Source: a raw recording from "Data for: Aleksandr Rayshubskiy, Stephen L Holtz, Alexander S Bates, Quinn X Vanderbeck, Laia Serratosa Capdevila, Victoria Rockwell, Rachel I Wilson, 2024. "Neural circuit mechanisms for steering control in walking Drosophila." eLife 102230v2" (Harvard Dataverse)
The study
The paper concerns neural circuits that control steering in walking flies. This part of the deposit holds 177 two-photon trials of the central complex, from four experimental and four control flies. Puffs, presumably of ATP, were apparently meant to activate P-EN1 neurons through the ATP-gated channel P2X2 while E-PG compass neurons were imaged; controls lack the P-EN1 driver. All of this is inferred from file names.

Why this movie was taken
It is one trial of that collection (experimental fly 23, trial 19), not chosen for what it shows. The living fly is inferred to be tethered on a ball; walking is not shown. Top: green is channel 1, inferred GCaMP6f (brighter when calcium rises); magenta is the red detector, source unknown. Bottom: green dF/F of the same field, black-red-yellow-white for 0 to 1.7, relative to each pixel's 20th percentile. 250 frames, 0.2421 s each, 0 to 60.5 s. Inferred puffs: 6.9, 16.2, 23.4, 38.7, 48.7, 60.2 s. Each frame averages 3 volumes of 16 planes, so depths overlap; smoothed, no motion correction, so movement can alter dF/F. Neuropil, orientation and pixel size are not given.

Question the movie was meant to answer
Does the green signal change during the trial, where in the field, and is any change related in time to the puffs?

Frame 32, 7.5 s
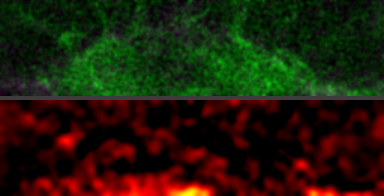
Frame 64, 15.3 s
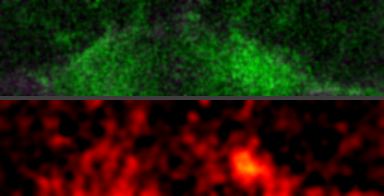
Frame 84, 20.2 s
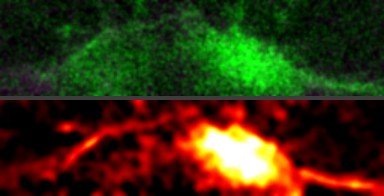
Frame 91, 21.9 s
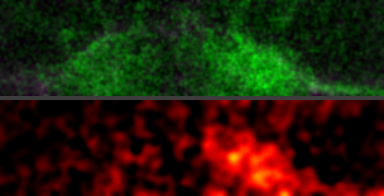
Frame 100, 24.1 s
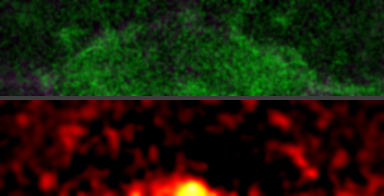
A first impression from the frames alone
Each of five testable puffs is followed by midline E-PG activity and loss of calcium in the original lobe. Frames and notes show dF/F rising near the midline edge about 0.3-0.7 s after the inferred puffs at 6.9, 16.2, 23.4, 38.7 and 48.7 s, while the original lobe falls to or below baseline. The recruited site is similar each time although the preceding lobe activity ranges from modest to saturated. This suggests (inference) that the P-EN1 drive sends the bump toward a fixed ring location. From established models, an offset push from uniform P-EN1 input should depend on the starting position. The starting lobe was the same each time, so fixed destination and fixed offset cannot be separated here. The site also lit at 13.6 and 32.1 s without a puff.

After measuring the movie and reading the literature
Puffs send fly compass signal to one spot
After each of five testable puffs the fly's compass signal left its place and activity appeared within about 0.6 seconds at the same visible edge of the imaged ring, an effect that the source paper's Methods already describe.

In a walking fly, E-PG neurons carry a bump of activity around the ellipsoid body as a compass, and PEN1 neurons push it when the fly turns. Here PEN1 cells are thought to carry an ATP-gated channel, so a puff should displace the compass.

First, what cannot be settled. In this movie the bump began in the same lobe before all five testable puffs, so a fixed destination and a fixed displacement look alike. Walking, PEN1 activity and the whole ring are not shown, and puffs were not randomised.

What is seen: after 5 of 5 puffs, calcium rises at the same visible point on the lower edge, reaching half its rise in 0.26-0.61 s, while the right lobe empties. The rise exceeds anything in 95 unpuffed frames with equally active lobes (0.71-1.73 against at most 0.62). The lobe loss does not pass that test: it falls as steeply without puffs, and the authors timed puffs by hand. A strip at the outer right edge also brightens after every puff, so the response is not one clean spot. Displacement and mean red signal are not locked to puffs, although red at the midline rises slightly.

Two other movies supply varied starts. In fly 17 trial 18, 5 of 5 puffs landed within 14 degrees from scattered starts; in fly 19 trial 1, 4 of 5 landed within 21 degrees and one did not. Landings were tighter than jumps in all 27 ellipse placements tried for each movie, and none of 61 shifted puff trains matched. A third movie, fly 17 trial 20, has one start and fits both models. One informative control movie, fly 04 with ten puffs, showed no repeatable landing; control fly 03 was too dim, and no puff-free movie was opened. The claim therefore covers two flies directly, and fly 23 only by extension.

Merging depths and cutting the field could misplace the site or blend two, but would not time it to the puffs.

The likely mechanism is that ATP reaches the same part of the bridge, excites the same PEN1 cells, and creates a bump that outcompetes the old one. That route is inferred.

None of this is new. The source, PMC12279373, which I opened, says in its Methods that the bump 'tended to jump to the same location in every trial' and that puff timing used that fact; its Figure 4 caption covers jumps and controls. What remains is a small quantification and a caution that the lobe loss is partly selected. Interest is low.

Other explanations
1. Fixed angular offset: fits fly 23 and fly 17 trial 20; disfavoured by varied starts in 2 movies from flies 17 and 19. About 15% for fly 23.
2. Puff-evoked real turning that rotates the bump: walking not shown, so untested. Same landing from different starts argues against; the paper places compensatory turns after the jump. About 4%.
3. Movement or depth shift: no locked displacement or mean red change, and larger movements do not reproduce the midline rise. The red detector is only a partial depth check, and a small red rise and the outer strip leave some room. About 3%.
4. Chance or hand-timing: explains much of the lobe fall; not the midline rise, where 95 state-matched frames reached at most 0.62 against 0.71-1.73. About 1%.
5. ATP acting without PEN1: no repeatable locked response in 1 informative control movie (10 puffs); the paper reports only occasional, likely coincidental, jumps in controls. About 2%.

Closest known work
Nearest: PMC12279373 (opened), the source. Same manipulation, bump jump, controls and same-location statement. Left as new: only numbers for a few trials (start, landing and jump concentration), no new idea.
Green et al. 2019, cited there as the prior PEN1 microstimulation study: known only through the source's text; searches 18 and 22 did not find it.
PMC5440168 (opened for key terms only): angular velocity integration by P-EN neurons; no match for P2X.
PMC10881397 (passages): ATP/P2X2 in the bridge, but on PFL2 cells, with turning measured instead of an E-PG jump.
PMC10881393 (opened for terms): no match for P2X or PEN stimulation.
PMC5320684 was guessed as a P-EN paper but is unrelated.

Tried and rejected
Movement and red-signal explanations of the midline rise. Chance alignment. Lobe decay alone as the cause of midline brightening, by unpuffed peaks and 95 state-matched frames. Fixed offset, in other flies. Ellipse placement, sector weighting and time window as the source of the tight landings. Withdrawn: lobe loss as independent evidence of a puff effect, because matched unpuffed falls reach -0.83. Control fly 03 rejected as evidence because no bump could be detected. The map at 60.2 s was blank because no post-puff frames remain. A check failed on a missing module.
Projection and averaging: each frame merges 16 planes and 3 volumes, so sites at different depths may overlap and events under 0.24 s are blurred; the field edge cuts the landing in fly 23 and part of the ring in fly 17. This could misplace the site or merge two sites, but a fixed projection cannot by itself lock a rise to the puffs. Clipping of dF/F was at most 2.5% of panel pixels in the two test movies.

